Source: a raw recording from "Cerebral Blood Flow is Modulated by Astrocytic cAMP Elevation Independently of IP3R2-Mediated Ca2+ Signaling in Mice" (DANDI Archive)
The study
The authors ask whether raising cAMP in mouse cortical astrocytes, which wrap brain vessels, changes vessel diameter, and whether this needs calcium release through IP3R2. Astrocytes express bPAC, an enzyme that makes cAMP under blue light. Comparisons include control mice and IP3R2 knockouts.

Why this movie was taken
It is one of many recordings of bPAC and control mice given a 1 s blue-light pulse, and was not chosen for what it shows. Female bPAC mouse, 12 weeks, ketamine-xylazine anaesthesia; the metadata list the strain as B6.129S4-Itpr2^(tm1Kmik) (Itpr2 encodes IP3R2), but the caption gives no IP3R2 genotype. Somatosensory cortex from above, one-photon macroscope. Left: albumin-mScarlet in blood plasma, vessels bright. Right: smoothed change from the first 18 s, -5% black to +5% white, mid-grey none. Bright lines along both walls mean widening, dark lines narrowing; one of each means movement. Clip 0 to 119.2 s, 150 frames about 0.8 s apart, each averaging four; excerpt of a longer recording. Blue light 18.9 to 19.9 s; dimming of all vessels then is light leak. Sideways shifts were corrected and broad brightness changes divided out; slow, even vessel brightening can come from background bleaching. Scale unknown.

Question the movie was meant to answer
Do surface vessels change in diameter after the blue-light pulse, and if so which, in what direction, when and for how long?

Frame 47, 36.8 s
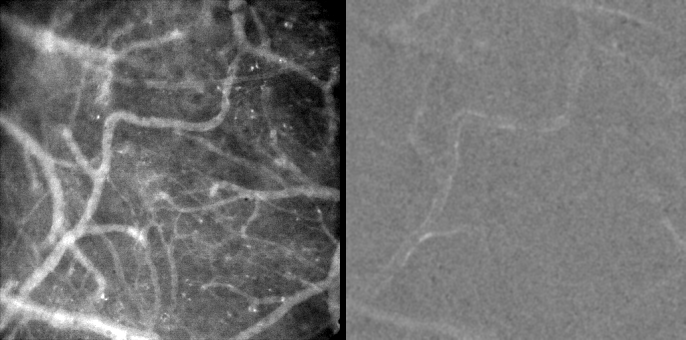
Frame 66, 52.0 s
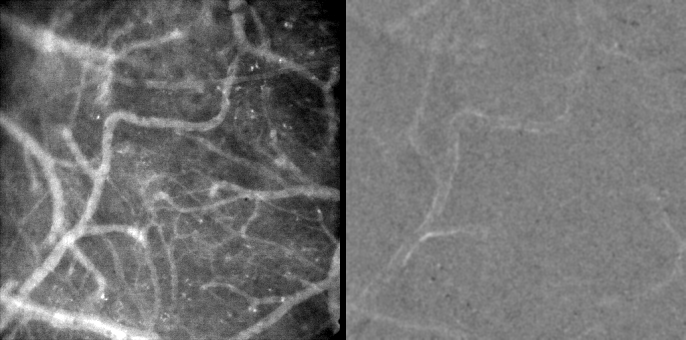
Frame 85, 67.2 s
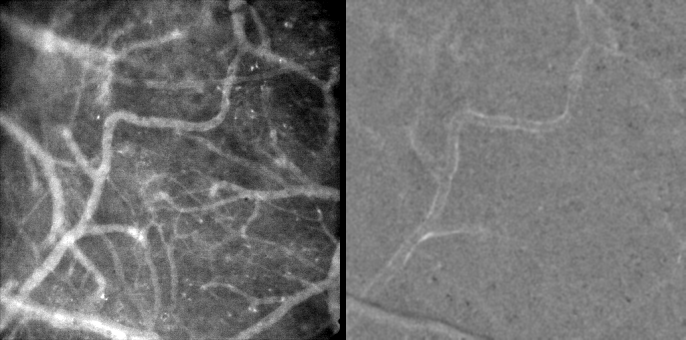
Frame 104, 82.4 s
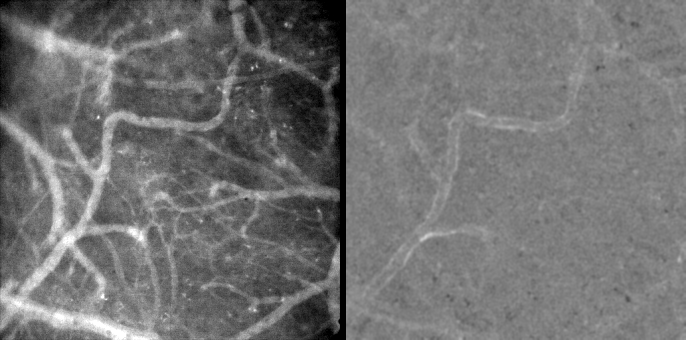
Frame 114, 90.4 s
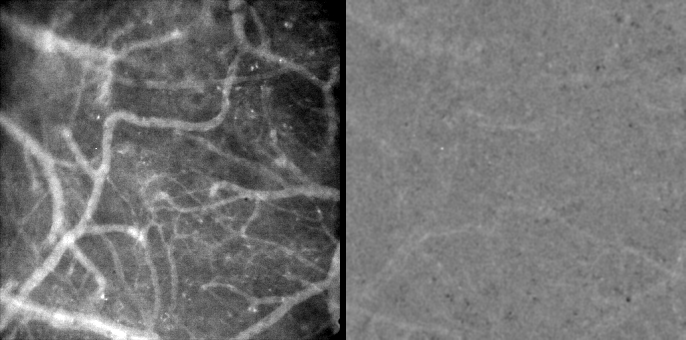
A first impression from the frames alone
Late, long arterial dilation that outlasts a 1 s light pulse by more than 90 s. Seen: paired pale lines follow both walls from about 36.8 s, strongest near 47 to 57 s. They are still present on the horizontal stretch at 119.2 s. The notes put the widening at up to about 10%, against pre-pulse swings of 2 to 3%. Most probable veins show no matching pair. Known: cAMP made by bPAC should decline much sooner than this after a short pulse. Inference: either a slow downstream relaxing signal or a spontaneous shift in tone under anaesthesia holds the muscle relaxed. If this animal proves to lack IP3R2, calcium release through that receptor would not be needed for the dilation. One recording cannot show that light was the cause.

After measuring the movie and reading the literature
Light-activated astrocytes, then an artery widens for minutes
After a one-second blue flash meant to raise cAMP in astrocytes, one branching brain-surface artery widened by about 8% and was still about 5% wide 100 seconds later; arteries also widened in two of three other recordings from bPAC mice, though more briefly, and in neither control.

Surface arteries of the cortex can relax when neighbouring cells signal to their muscle. Here astrocytes carry bPAC and get one second of blue light. The first reader saw a late, long widening of a winding vessel and its branches. The widening is real: 6 of 6 segments gain 5 to 10%, with a tree mean of +7.7% from 48 to 88 s against a pre-pulse SD of 1.2%, and about +5.5% remains at the end. Both walls move out in five segments, lumen brightness hardly changes, two probable veins move 1% or less, and synthetic stretches are recovered. Averaging four frames and dividing out broad brightness cannot produce opposite movement of two walls in one tree only. The excerpt does limit the claim: only 18 s of baseline, and no return to baseline is seen.

What is missing comes next. There is no repeat pulse in this field, no long dark epoch, no cAMP signal and no genotype. The other field of this mouse shows 0 of 28 segments widened early, although its vessels also lack clear vasomotion.

"Late" needs correction. The best ramp starts at 19.5 s, 95% range 14 to 24 s, and lasts about 30 s; a start at 33-36 s fits worse. Still, the first 10 s lie inside pre-pulse swings. Shared dips near 34 and 91 s show that vasomotion continues on a raised baseline.

Across movies, traced automatically, segments above +3% at 27-45 s number 8/26 here, 10/25 and 14/19 in two other bPAC mice, and 1/22 and 0/16 in controls. So widening follows light in 3 of 4 bPAC movies and 0 of 2 controls. That ties the start to bPAC and light, in few animals. The duration does not repeat: arteries in the other two mice halve by 56 and 72 s and are near or below baseline by about 110 s. Some veins also widen slowly, and control 202 drifts up by 1 to 2%.

Why it lasts is untested. In neurons, current driven by bPAC-made cAMP halves in about 10 s, but kinase activity after a flash of a related enzyme takes about ten minutes to settle. Slow downstream signalling or anaesthetic drift of tone would both do.

The record's title already states the general effect; the paper could not be read. The nearest opened paper, bPAC in mural cells, shows a faster flow rise peaking near 11 s. What is left is an unusually long tail in one trial. It cannot speak to IP3R2.

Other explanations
1. Light-started dilation plus a spontaneous tone shift under ketamine-xylazine. For: shared dips at 34 and 91 s show strong spontaneous change; arteries in 154 and 155 are back near or below baseline by about 110 s. Against: nothing direct. About 40%; a version of the best explanation.
2. Wholly spontaneous shift. For: one trial; early rise within pre-pulse noise; 188 from the same mouse negative. Against: fitted onset at the pulse; 3 of 4 bPAC movies against 0 of 2 controls. About 15%. Two controls with one trial each cannot exclude it.
3. Direct light or heat effect on vessels. For: control 202 drifts up 1-2% after light. Against: 1 of 22 and 0 of 16 control segments above +3% early; another study ran a blue-light test in wild-type mice as a heat control. About 3%.
4. Bleaching, focus, motion or processing. Against: both walls in 5 of 6, flat lumen, two stable veins, blur test. About 2%.
5. Slow decay particular to an Itpr2-mutant or high-expressing animal. Genotype unknown, one animal; untested. About 10%, overlapping with the best explanation.

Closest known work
Nearest that I opened: PMC10771846 (passages). bPAC in mural cells, not astrocytes; after 1 s of blue light, Doppler blood flow rose 28%, peaked at about 11 s and fell with tau off about 24.5 s (my reading of a flattened table). Same enzyme, pulse length and direction; different cell and readout, and faster. Left as different here: astrocyte expression and a tail of about 100 s in one trial.

Source paper (Vittani et al. 2024, no PMC id found, not opened): same manipulation and, by title, same general effect.

PMC10487464 (opened, passages): same plasma label and region; optogenetic Gq calcium signalling in astrocytes did not change vessel diameter.

PMC4468581 (opened, passages): channelrhodopsin in astrocytes; brief flash, fast transient rise in flow (onset about 0.7 s).

PMC8522238 (opened, passages): in neurons, current driven by bPAC-made cAMP halves in about 10 s, but PKA activity after a 2 s flash of a related enzyme returns in about 10 min, so a slow downstream effect is plausible.

PMC9780254 (opened, passages): astrocyte calcium amplifies late dilation during 30 s whisker stimulation.

PMC6981284 (opened, passages): astrocytic cAMP and calcium under noradrenaline; no vessel result seen.

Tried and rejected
Onset only at 33-36 s: fits worse (SSE 122 against 77). An exponential rise from about 20.5 s fits slightly worse than a ramp (86 against 77). Bleaching, brightness and blur: rejected as a full account. Bottom vessel as a second dilating vessel: not accepted (shift, frame edge). Hand-picked segments could favour responders, so automatic tracing was run in all six movies; it kept the pattern. It also picked up single outliers, e.g. one control 202 segment at +3.3 and +5.1%. Movie 188 as a clean negative: uncertain, since its measured vessels have pre-pulse SD of only 0.3% and no clear vasomotion, and two vessels change lumen brightness; still counted against. Half-decay times for 154 and 155 are first crossings on smoothed traces. Artery and vein identity comes from shape and vasomotion, not a marker.

